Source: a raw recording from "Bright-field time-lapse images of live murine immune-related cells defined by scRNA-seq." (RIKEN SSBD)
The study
The depositors filmed single live mouse cells in bright field, then isolated each with an automated cell picker and profiled it by single-cell RNA sequencing, which gave its type. One set covers three cell lines (T cell, leukemia, hematopoietic progenitor); the other covers primary peripheral blood mononuclear cells (CD4+ T, CD8+ T and B cells).

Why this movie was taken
It is one of many recordings pairing a live cell's appearance over time with its sequencing-defined type, and was not chosen for any event. It shows one primary B cell; any other cell in view would be of unknown type. No treatment, stimulus or control is recorded; medium, temperature and substrate are unknown. Imaging is greyscale transmitted light (Nikon Ti2-E, 20x), in one focal plane, with no fluorescent marker; brightness is optical contrast and depends on focus. There are 30 frames, 1 min apart, 0 to 29 min. The field is 32 x 32 µm, enlarged 4x to 400 x 400 px (0.08 µm per pixel as shown), with fixed contrast and no averaging or dropped frames. The crop appears re-centred on the cell in each frame (inferred), so travel cannot be measured.

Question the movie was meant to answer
What do the shape, size, outline and internal texture of this B cell look like over 29 min, and do they change or stay the same?

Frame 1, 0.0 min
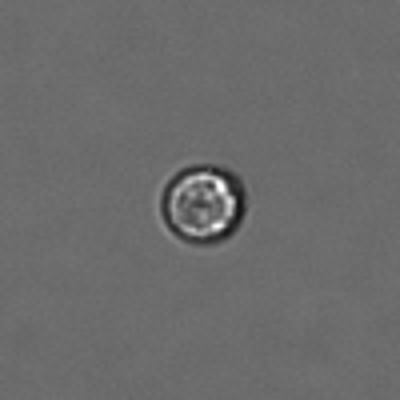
This B cell is a small, round, apparently quiescent lymphocyte at the start of the recording. It measures about 6 to 7 µm across the dark rim, the size expected of a resting mouse B cell; activated blasts are typically larger. In such cells a nucleus rich in condensed chromatin fills most of the volume, wrapped by a thin shell of cytoplasm holding a few mitochondria and other organelles. Cortical actin under the plasma membrane, with myosin and membrane-linking ERM proteins, keeps a suspended cell round, while microvilli too fine to resolve here usually cover its surface. Chemokines, adhesion or antigen-receptor signalling can break that symmetry, producing a leading edge and a uropod, or spreading.

The outline is nearly circular, with no lamellipod, uropod or large bleb. The mottled interior probably reflects clumped chromatin and overlying organelles, although one unlabelled focal plane cannot separate them. The periphery is uneven: one flank has brighter patches and a slight bulge, perhaps organelles gathered where the cytoplasm is thicker, or a small cortical protrusion. The sharp, refractile edge suggests an intact membrane. With no recorded stimulus, the movie asks whether this cell holds its form or remodels its cortex and contents over 29 min.

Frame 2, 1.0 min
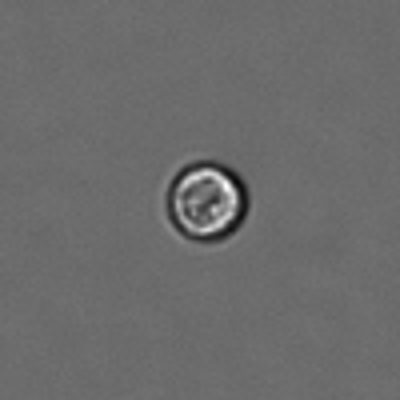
The B cell keeps its size and round form over this minute, while the surface irregularity on one flank smooths out and the interior pattern rearranges. The bright patches and notched bulge there have given way to a more continuous ring, with one brighter stretch left on the same side. A small ruffle or cluster of microvilli may have been drawn back as cortical actin turned over, which in other lymphocytes takes seconds to a minute.

Inside, the central dark band and neighbouring bright spots are replaced by an oblique dark area with bright spots beside it. Condensed chromatin is unlikely to be repacked this thoroughly in a minute, so the cell more probably rolled or tilted, or mitochondria and vesicles moved over the nucleus. A small focus shift could also alter both ring and texture, so a true retraction is not established. No leading edge or uropod appears, so there is still no sign of polarization.

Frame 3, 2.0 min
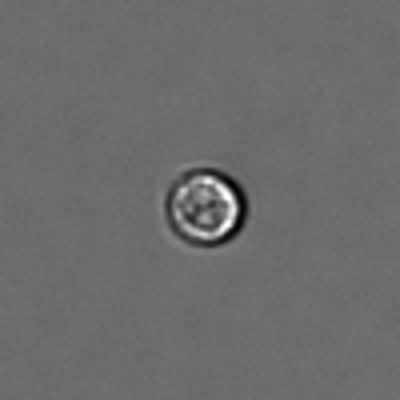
The B cell stays round and 6 to 7 µm across while it is carried along, its contents change pattern again and a small irregularity appears at its edge. The faint background texture slides past it by about 8 µm and then 10 µm in the first two minutes, in nearly the same direction. If that texture is fixed to the dish or optics, this small round cell is travelling without a front or rear, so it is probably unattached and drifting. The oblique dark area has broken into separate dark patches between two paler regions. A drifting sphere can roll, bringing different chromatin clumps and organelles into the focal plane; organelle movement over the nucleus could contribute, and focus drift is not excluded.

Opposite the brighter flank, the rim is paler and slightly notched, and the bright ring inside it is broken. This might be a shallow ruffle, a tuft of microvilli or an organelle beneath the membrane, either newly formed or rotated into view. The brighter flank itself has kept its side while the interior changed, so it may be partly uneven illumination rather than the organelle cluster suggested earlier. The edge change remains local, with no sign of spreading or polarization.

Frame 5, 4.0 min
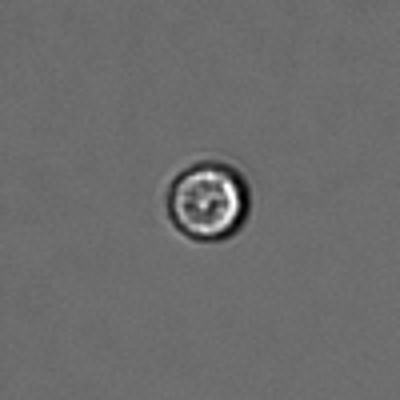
The B cell remains round and unpolarized while its interior keeps changing and its edge recovers an almost even contour. At 3 min, elongated dark patches flanked an oblique pale band and the rim was slightly angular. By 4 min, dark patches surround a small bright central spot, and the inner ring is nearly continuous where it was notched at 2 min. That notch therefore marked no lasting protrusion: cortical actin may have smoothed a small ruffle, or the feature rotated out of the focal plane.

Nuclear contents do not normally reshuffle this far each minute, so rolling or tilting still seems likeliest, perhaps with organelles shifting over the nucleus. The brighter flank stays on one side throughout, strengthening the case that it is partly optical, since a rolling cell would carry a fixed organelle cluster around with it. A focus change could also produce the central spot and cleaner ring. The steady diameter gives no sign of swelling or spreading.

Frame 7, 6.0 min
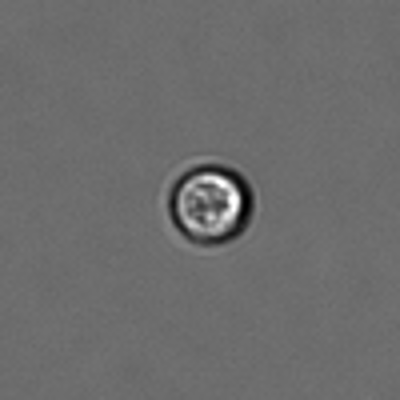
The B cell holds its round shape and 6 to 7 µm diameter while small edge irregularities come and go and its contents shift again. At 5 min the rim opposite the brighter flank is paler and the inner ring interrupted; by 6 min that stretch has closed, and a fainter irregularity lies elsewhere on the rim. Brief, local changes like these could be microvilli or small ruffles built and withdrawn by cortical actin, or fixed surface features turning through view. Neither grows into a protrusion or sets up a front and rear.

A bright spot sits near the centre at 4 min and about 1 µm off centre at 5 and 6 min. If it is the same organelle or vesicle, a slight roll or cytoplasmic movement could carry it that far, but one-minute sampling cannot confirm its identity. The broader inner ring and wider halo at 6 min suggest the cell also shifted relative to focus, so part of the new texture may be optical rather than nuclear reorganization.

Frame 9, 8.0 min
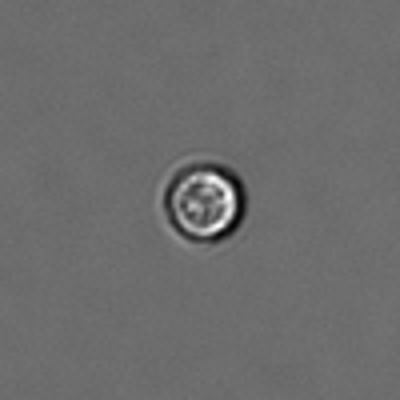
The B cell exposes its most conspicuous edge irregularity since the start, then regains a nearly even contour within a minute, without polarizing. At 7 min the rim obliquely opposite the brighter flank is pale and the inner ring is broken by a dark spot with bright spots around it; by 8 min the ring has closed there, leaving only a slightly paler rim.

Because this feature lies at or inside the rim, it could be a pocket of organelles beneath the membrane. In resting lymphocytes the centrosome, Golgi and many mitochondria often cluster where the nucleus is indented, and rolling could bring such a pocket into profile and away again. A brief ruffle drawn back by cortical actin is the alternative. Rim breaks have now recurred on roughly this side, which free rolling alone would not predict, so limited rocking, a locally active cortex or uneven illumination may contribute. Diameter is essentially unchanged, and the interior pattern has again been replaced.

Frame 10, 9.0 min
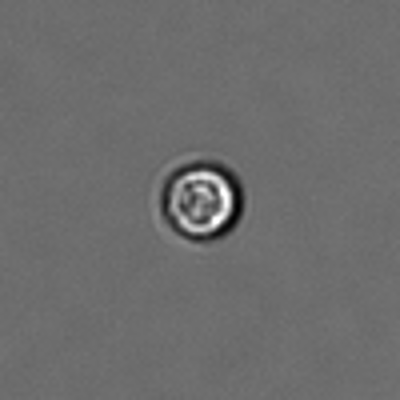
The B cell stays round and unpolarized at about 6.6 µm across, and the clearest change is again in how its contents appear. The scattered patches of 8 min give way to a bright curved band, partly encircled by dark patches, within a narrower mottled centre. The inner ring has thickened and the halo has widened, as at 6 min, so a small shift of the cell relative to focus probably explains part of this. The nucleus need not have shrunk or its chromatin condensed. Slight rolling or organelle movement could account for the rest.

A small nick appears in the inner edge of the rim, opposite the brighter flank, where earlier breaks also appeared. Its return to roughly this side favours rocking of a fixed surface or organelle feature, a locally active patch of cortex, or uneven illumination over free tumbling. It remains too small and local to indicate a leading edge or spreading.

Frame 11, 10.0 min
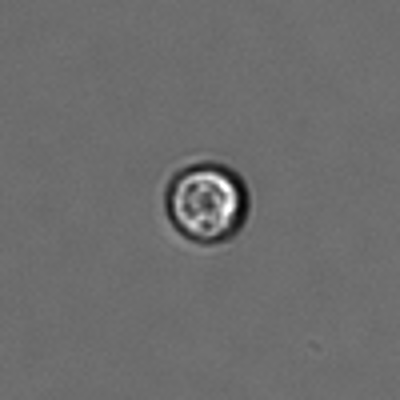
The B cell stays round and unpolarized at nearly the same diameter, but the inner side of its edge now changes on the brighter flank. The nick opposite that flank has closed, while part of the brighter flank itself has lost its bright inner ring and shows a shallow inward step beside a thicker dark rim. The outer contour stays smooth there, so this is more likely an organelle or a local difference in cytoplasmic thickness beneath the membrane than a protrusion or a deep fold.

The curved bright band of 9 min is replaced by a dark centre with separate dark patches around it, one lying close to the rim within a pale surround. Loss of the old nick, a new irregularity elsewhere and a changed interior together fit another roll or tilt, though cortical remodelling and organelle movement could contribute. The thinner inner ring and wider mottled centre reverse the 9 min change, supporting a focus effect rather than nuclear shrinkage.

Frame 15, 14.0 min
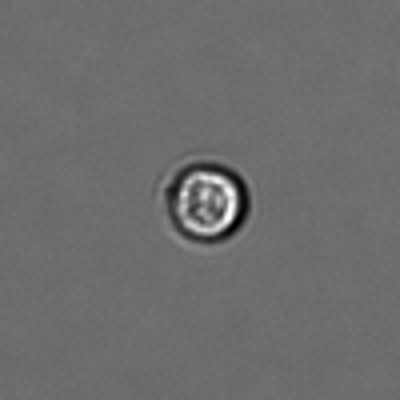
The B cell now pushes out, or turns into view, its first distinct outward projection, while the rest of the cell stays round. The inner ring opposite the brighter flank is crossed by a dark streak at 12 min, the rim there turns pale and broad at 13 min, and by 14 min a dark point juts about 0.5 µm beyond the outline. This sequence could be a microvillar tuft or small ruffle built by cortical actin, a tiny bleb, or an attached vesicle rotating into profile. It is too small to be a uropod or leading edge.

A faint speck shifts 8 to 10 µm per minute relative to the cell from 10 to 13 min, and the background texture shifts by the same amounts, so the speck is part of that background rather than a separately floating particle. The cell is therefore moving across it, and has covered about 120 µm in a nearly constant direction since the start. The new point does not face the direction of travel. A lymphocyte crawling that fast would normally be polarized, so passive drift, probably with rolling, is likelier and could explain the changing interior.

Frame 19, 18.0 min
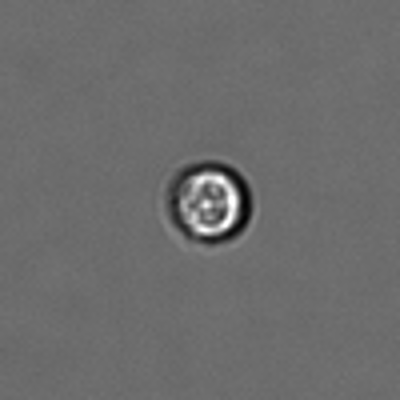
The B cell loses its small projection within a minute and then twice shows what looks like an off-centre pocket of cytoplasm, while staying round, unpolarized and about 6.7 µm across. By 15 min only a pale, uneven rim marks the projection's site, so actin may have withdrawn a ruffle or microvillar tuft, or the feature turned out of profile.

At 16 min bright granules reach a thinned rim on the side away from the brighter flank. The inner ring largely closes there at 17 min, when a slight angle appears on the brighter flank, and granules return between the mottled centre and the rim at 18 min. This strengthens the earlier idea of organelles, perhaps mitochondria and Golgi, gathered beside an eccentric or indented nucleus. The inner ring is habitually weaker on that side, so illumination may decide where granules show.

The cell's drift slows to about 4 and then 3 µm per minute between 14 and 16 min before recovering to 8 and 12 µm, yet the central pattern changes just as completely in the slow minutes. Even 3 µm of rolling would turn a cell this small by about 50°, so rolling remains possible, but turning in place or organelle movement could do the same. There is no swelling, lasting bleb or spreading.

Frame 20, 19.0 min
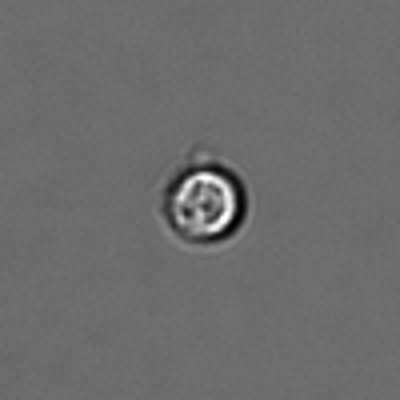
The B cell now carries its largest outward feature so far, a faint, rounded protrusion reaching about 1 µm beyond a rim that was smooth there at 18 min. Its weak contrast suggests a thin or organelle-poor structure, such as a small bleb, where membrane briefly detaches from cortical actin and fills with cytosol, or a thin actin-driven ruffle. The dark rim runs unbroken beneath it, so it could also be a vesicle or debris touching the cell, or a fold turned into profile from another plane. Two tiny points on the neighbouring rim, on the side away from the brighter flank, hint that surface activity may not be confined to one spot.

The granular pocket on that side now holds a distinct dark spot, and the inner ring opens beside it, consistent with an off-centre nucleus and organelles seen at a new angle. The body stays round at about 6.6 µm, so the cell has not polarized.

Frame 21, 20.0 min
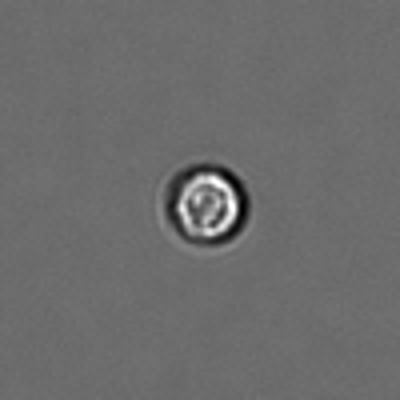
The B cell loses its faint protrusion within this minute and returns to a smooth, round, unpolarized form at about 6.6 µm across. The two tiny points on the neighbouring rim have also gone, and the granular pocket with its dark spot is replaced by a closed, slightly angular inner ring around a compact mottled centre. Because surface and interior features disappeared together, one roll or tilt explains them more simply than separate retractions.

Active withdrawal is still possible: in other cells, small blebs regain an actin-myosin cortex and retract within about a minute or two, and ruffles can collapse faster. Loosely attached debris could also have detached, though none is visible nearby. The dark rim is broader on the side away from the brighter flank, so a focus change may contribute to the narrower centre. The unchanged diameter shows that, whatever its origin, the protrusion did not lead to spreading or lasting blebbing.

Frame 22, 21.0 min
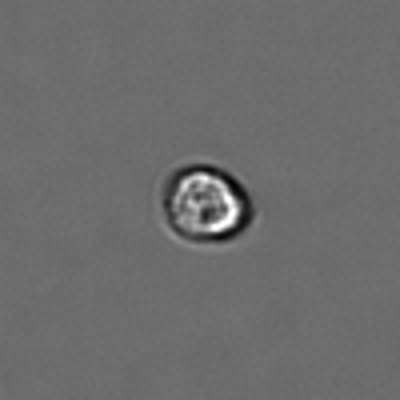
The B cell departs clearly from a circle for the first time, becoming a blunt, lopsided egg about 7.5 by 6.2 µm, after being close to 6.7 µm across and nearly round a minute ago. It bulges to a rounded corner on the brighter flank, beside a flattened stretch of edge. The projected area changes by only about 1%, so the cell has probably changed shape rather than swelled. Rolling of a sphere cannot produce this. Uneven actomyosin tension could, with cortex tightening in one region and cytoplasm pushed toward a weaker one, although a cell already somewhat flattened could also have tilted.

Opposite the corner, the granular pocket reappears against a thinned rim, with a tiny dark point on the edge, and a large dark patch now lies off centre. In polarized lymphocytes many organelles gather behind the nucleus, so this could be an early front-rear axis. However, the cell moves nearly 13 µm across the background in this minute, and the corner points about 60° away from that path, so it is not acting as a leading edge. Passive rolling still fits the travel and changing interior, but the egg shape needs something more.

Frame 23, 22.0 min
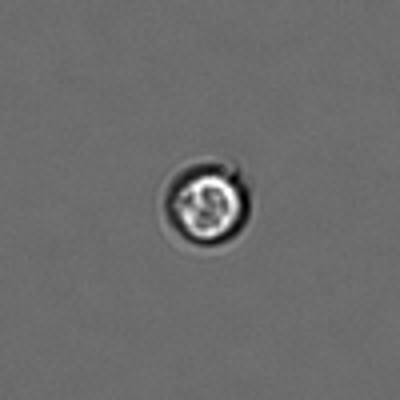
The B cell has rounded up again within a minute, to about 6.7 µm in both directions, so the egg shape at 21 min was no lasting front-rear axis. Its projected area is almost unchanged, which fits a brief imbalance in cortical tension that actomyosin and membrane tension evened out. A slightly flattened cell tilting back would look similar.

On the stretch of edge that was flattened, a compact dark point now juts about 0.5 µm outward beside a pale cleft in the dark rim. The inner ring runs unbroken beneath it, so the feature is superficial: perhaps a folded ruffle, a microvillar tuft, or a small vesicle or particle on the membrane. Its position hints at local cortical activity there, but rotation into profile is equally possible.

Away from the brighter flank, the granular pocket is now a wedge with a dark spot, beside an off-centre mottled region that is probably the nucleus. The thicker inner ring may partly reflect focus.

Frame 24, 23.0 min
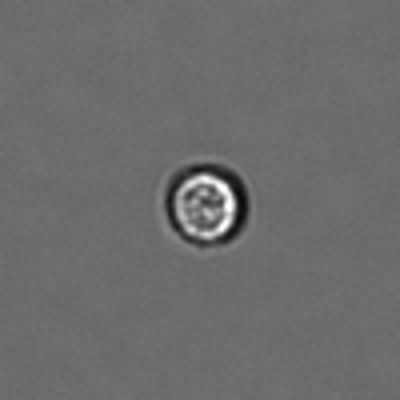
The B cell loses its pointed projection and the neighbouring cleft within this minute, returning to a smooth, nearly circular form about 6.7 µm across. The granular wedge on the far side disappears at the same time, and a closed inner ring now surrounds a centred mottled region. As at 20 min, surface and interior change together. One large turn could do this: the projection and the pocket lay about 110° apart around the rim, so turning could carry both out of the focal plane, stacking organelles over or under the nucleus so that it looks central. The cell moves about 12 µm across the background in this minute, so there is ample travel for it to roll, although rolling itself is not seen.

Actin-driven withdrawal of a ruffle or microvillar tuft within a minute is also plausible, and an attached particle could have come loose, though none is visible nearby. A faint nub on another part of the rim is too small to call a new protrusion. The even outline gives no sign that the egg shape at 21 min began polarization.

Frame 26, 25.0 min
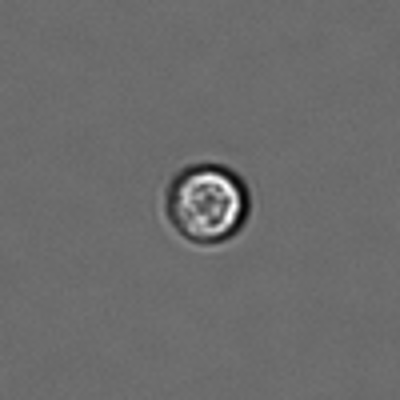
The B cell stays round and close to 6.7 µm across, and again shows its granular pocket after two minutes with a mostly closed inner ring. At 24 min the mottled centre is compact, with a broad dark rim on the far side from the brighter flank and only a slight angle there. By 25 min that rim is paler, granules reach it through the opened ring, and the mottled region, probably the nucleus, sits toward the brighter flank. The faint nub of 23 min has gone without growing.

The pocket has now returned several times to this same side, although the cell has moved more than 200 µm across the background and is evidently not held in place. Free tumbling should show a pocket all around the edge. The inner ring, however, has been weakest on this half of the cell in every frame, so uneven illumination may simply reveal whatever granules turn up there. Alternatively, a pocket lying near the axis about which a drifting cell rolls would stay on one side, as would one in a cell that drifts while only rocking. Organelle movement around the nucleus remains possible. There is no front, uropod or spreading.

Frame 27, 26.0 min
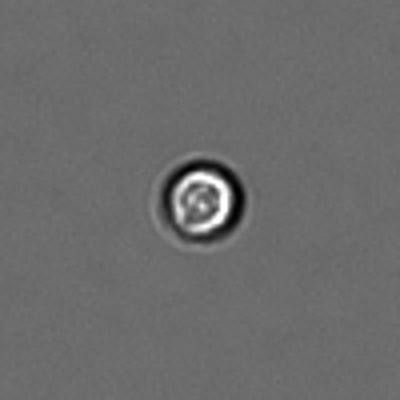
The B cell keeps a nearly smooth, round outline of about 6.8 µm and stays unpolarized, while its granular pocket shrinks. On the side where the pocket lay a minute ago a pale grey fringe follows the dark rim, but it stands out by no more than about 0.2 to 0.3 µm, within the rim's usual unevenness. It could be a very low bleb or ruffle, but it is too slight to count as a protrusion. The inner ring is also at its brightest and the halo at its strongest so far, so a focus shift may account for it.

The pocket is now a dark wedge pointing from the compact mottled centre through a weak stretch of the inner ring, and the probable nucleus looks more central. A turn of the drifting cell, or organelles moving around the nucleus, could produce this. The thicker ring and narrower centre fit the focus shift, so they need not mean that the nucleus shrank.

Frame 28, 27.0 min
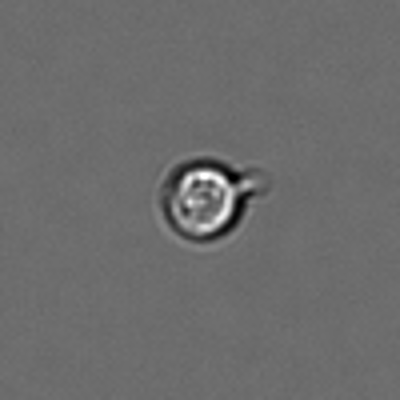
The B cell now extends by far its largest protrusion, on the brighter flank where the rim was smooth a minute ago. It reaches about 2 to 2.5 µm outward and is roughly 2 µm wide. Unlike the feature at 19 min, it interrupts the dark rim: a bright neck between dark collars leads to a faint, rounded cap, suggesting continuity with the cytoplasm. Actomyosin pressure could have forced cytosol through a weakened or detached patch of cortex as a bleb, or actin assembly could have pushed out a thin pseudopod. A platelet or vesicle stuck to the membrane, or a fold rotated into profile, remains possible.

The body stays round at about 6.6 µm; so small a lobe would need only a few percent of cell volume. A dark spot and bright granules lie roughly opposite the protrusion, as organelles behind a front would. Yet the lobe points about 70° to the side of the cell's drift across the background, so it is not leading that movement, and one frame does not establish polarity.

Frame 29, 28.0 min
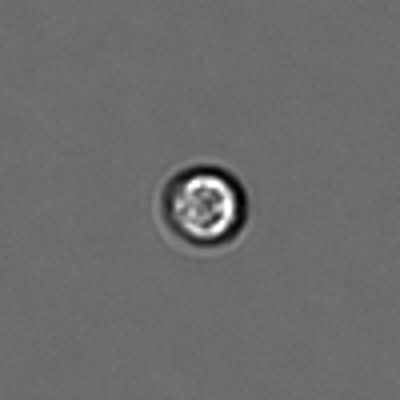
The B cell has lost its large protrusion within a minute and is round again at about 6.7 µm, so the lobe did not become a stable front or start spreading. The dark rim is thick and unbroken where the neck had been, with no stump or scar. If the lobe was a bleb, actin probably reassembled beneath its membrane and myosin drew it back; in other cells blebs retract over 1 to 2 min (PMC4632591). A thin pseudopod could also collapse this fast.

Tilting out of profile is not excluded. Hiding a lobe this long behind the body would take a turn of roughly 50° or more, which rolling over only 3 µm would supply, and the cell moves about 8 µm across the background in this minute. But simple rolling along that path would turn it about an axis within roughly 20° of the lobe, leaving the lobe in profile, so real withdrawal or loss seems somewhat likelier. Granules still reach the rim on the side away from the brighter flank, with the mottled, probably nuclear region toward that flank, though they may not be the same granules. A platelet or vesicle could instead have detached and drifted away, although none is visible nearby.

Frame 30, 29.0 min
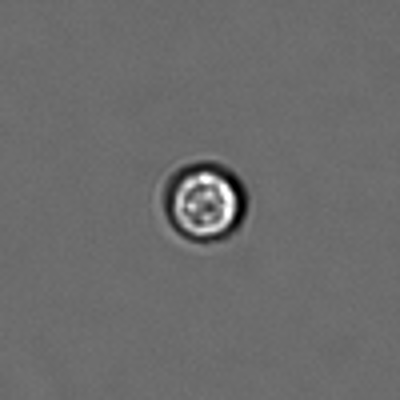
The B cell ends the recording round and unpolarized, about 6.7 µm across, with no new protrusion where the 27 min lobe had been. Its granular pocket has disappeared again: a closed inner ring surrounds a centred mottled region, probably the nucleus, with a dark spot and several bright ones. As at 23 min, a turn that stacks organelles above or below the nucleus could do this; organelle movement or a focus shift might contribute.

Over 29 min the cell conserves its size and rounded form, while surface features and the brief egg shape never outlast a frame or two. The dark rim and inner ring have gained contrast since the start, probably from a slow focus change rather than denser contents. Relative to the background texture, the cell has also covered about 250 µm along an almost straight path, at roughly 9 µm per minute, while staying round. This fits a small, unattached lymphocyte carried by its medium, probably rolling, whose cortex restores its shape. Intermittent ruffling or blebbing is likely for the largest changes but unproven, and nothing indicates sustained activation, crawling or death.

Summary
This primary B cell behaves like a small, resting lymphocyte that is carried along unattached. Such cells have a large nucleus, a thin cytoplasmic shell, and an actomyosin cortex that pulls the membrane toward a sphere. Relative to the faint background texture it covers about 250 µm in 29 min along an almost straight path, roughly 9 µm per minute, without ever forming a lasting front or rear. Passive drift, probably with rolling, is likelier than crawling. From 0 to 10 min the cell stays round, 6 to 7 µm across, with only slight rim irregularities, while its internal pattern changes almost every minute. Rolling, turning in place, organelle movement and focus shifts could all contribute.

Larger surface features appear later: a small point at 14 min, a faint rounded protrusion at 19 min, a blunt egg shape at 21 min, a compact point at 22 min and a 2 to 2.5 µm lobe at 27 min. Each is gone or nearly gone a minute later, as expected if cortical tension restores the sphere after brief blebs or ruffles (in other cells blebs retract over 1 to 2 min, PMC4632591), although rotation or attached particles could mimic some. None points along the direction of travel. The cell ends round, without lasting polarity, spreading or swelling.

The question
The movie answers this partly. Size and overall shape are clear: the cell is about 6.6 to 6.8 µm across and nearly circular at 0, 8, 23 and 29 min, so both are conserved apart from the brief egg shape at 21 min (about 7.5 by 6.2 µm, with area almost unchanged). The outline is mostly smooth but interrupted briefly, most clearly at 19 and 27 min. The internal texture does not stay the same: a mottled centre inside a bright ring is rearranged so far each minute that successive frames match little better than distant ones, and a granular pocket opens on one side at 19 min but not at 23 or 29 min. Rim and ring contrast also rise over the recording, probably through slow focus drift. One unlabelled focal plane cannot show whether contents move, the cell turns, or focus shifts.

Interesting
1. The cell travels steadily while round. A CD8+ T cell from the same plate drifts in nearly the same direction at a similar speed, about 7 µm per minute, whereas two B cells on other plates show little net travel. That suggests flow or tilt in the dish rather than motility. Confidence is moderate to high for movement across the background, moderate for passive drift. Tracking inert beads alongside the cells would test it.

2. The distinct outward features all appear from 14 min onward, and the largest comes at 27 min. The cortex may become more active late, perhaps through contact, handling or light stress, or rising contrast may make thin features easier to see. Another B cell of the dataset, barely travelling, also makes a brief point and a bright-necked spike at 12 and 14 min, so such features need neither drift nor a late time. Confidence in a late increase is low. Filming F-actin and membrane every few seconds, with varied light dose, would separate blebs, ruffles and attached particles.

3. The granular pocket keeps returning away from the brighter flank (for example at 16, 18, 19, 22, 25 and 28 min). The inner ring is weakest on that half of the cell in every frame, so illumination may favour that side; an off-centre nucleus with organelles beside it, lying near the axis of rolling, is an alternative. Texture also changes in most minutes in the barely travelling B cell, so rolling along the dish is not required. Confidence is low for the pocket's cause. Nuclear, mitochondrial and centrosome dyes in 3D would test it.

4. The egg shape at 21 min is gone by 22 min with little area change, and its corner points about 60° off the path. It could be a brief cortical imbalance or an aborted attempt at polarity, or a flattened cell tilting. Confidence is low. Other B cells in the dataset do elongate, so the conditions allow polarization. 3D imaging with a myosin reporter, with and without myosin inhibition or chemokine, would discriminate.

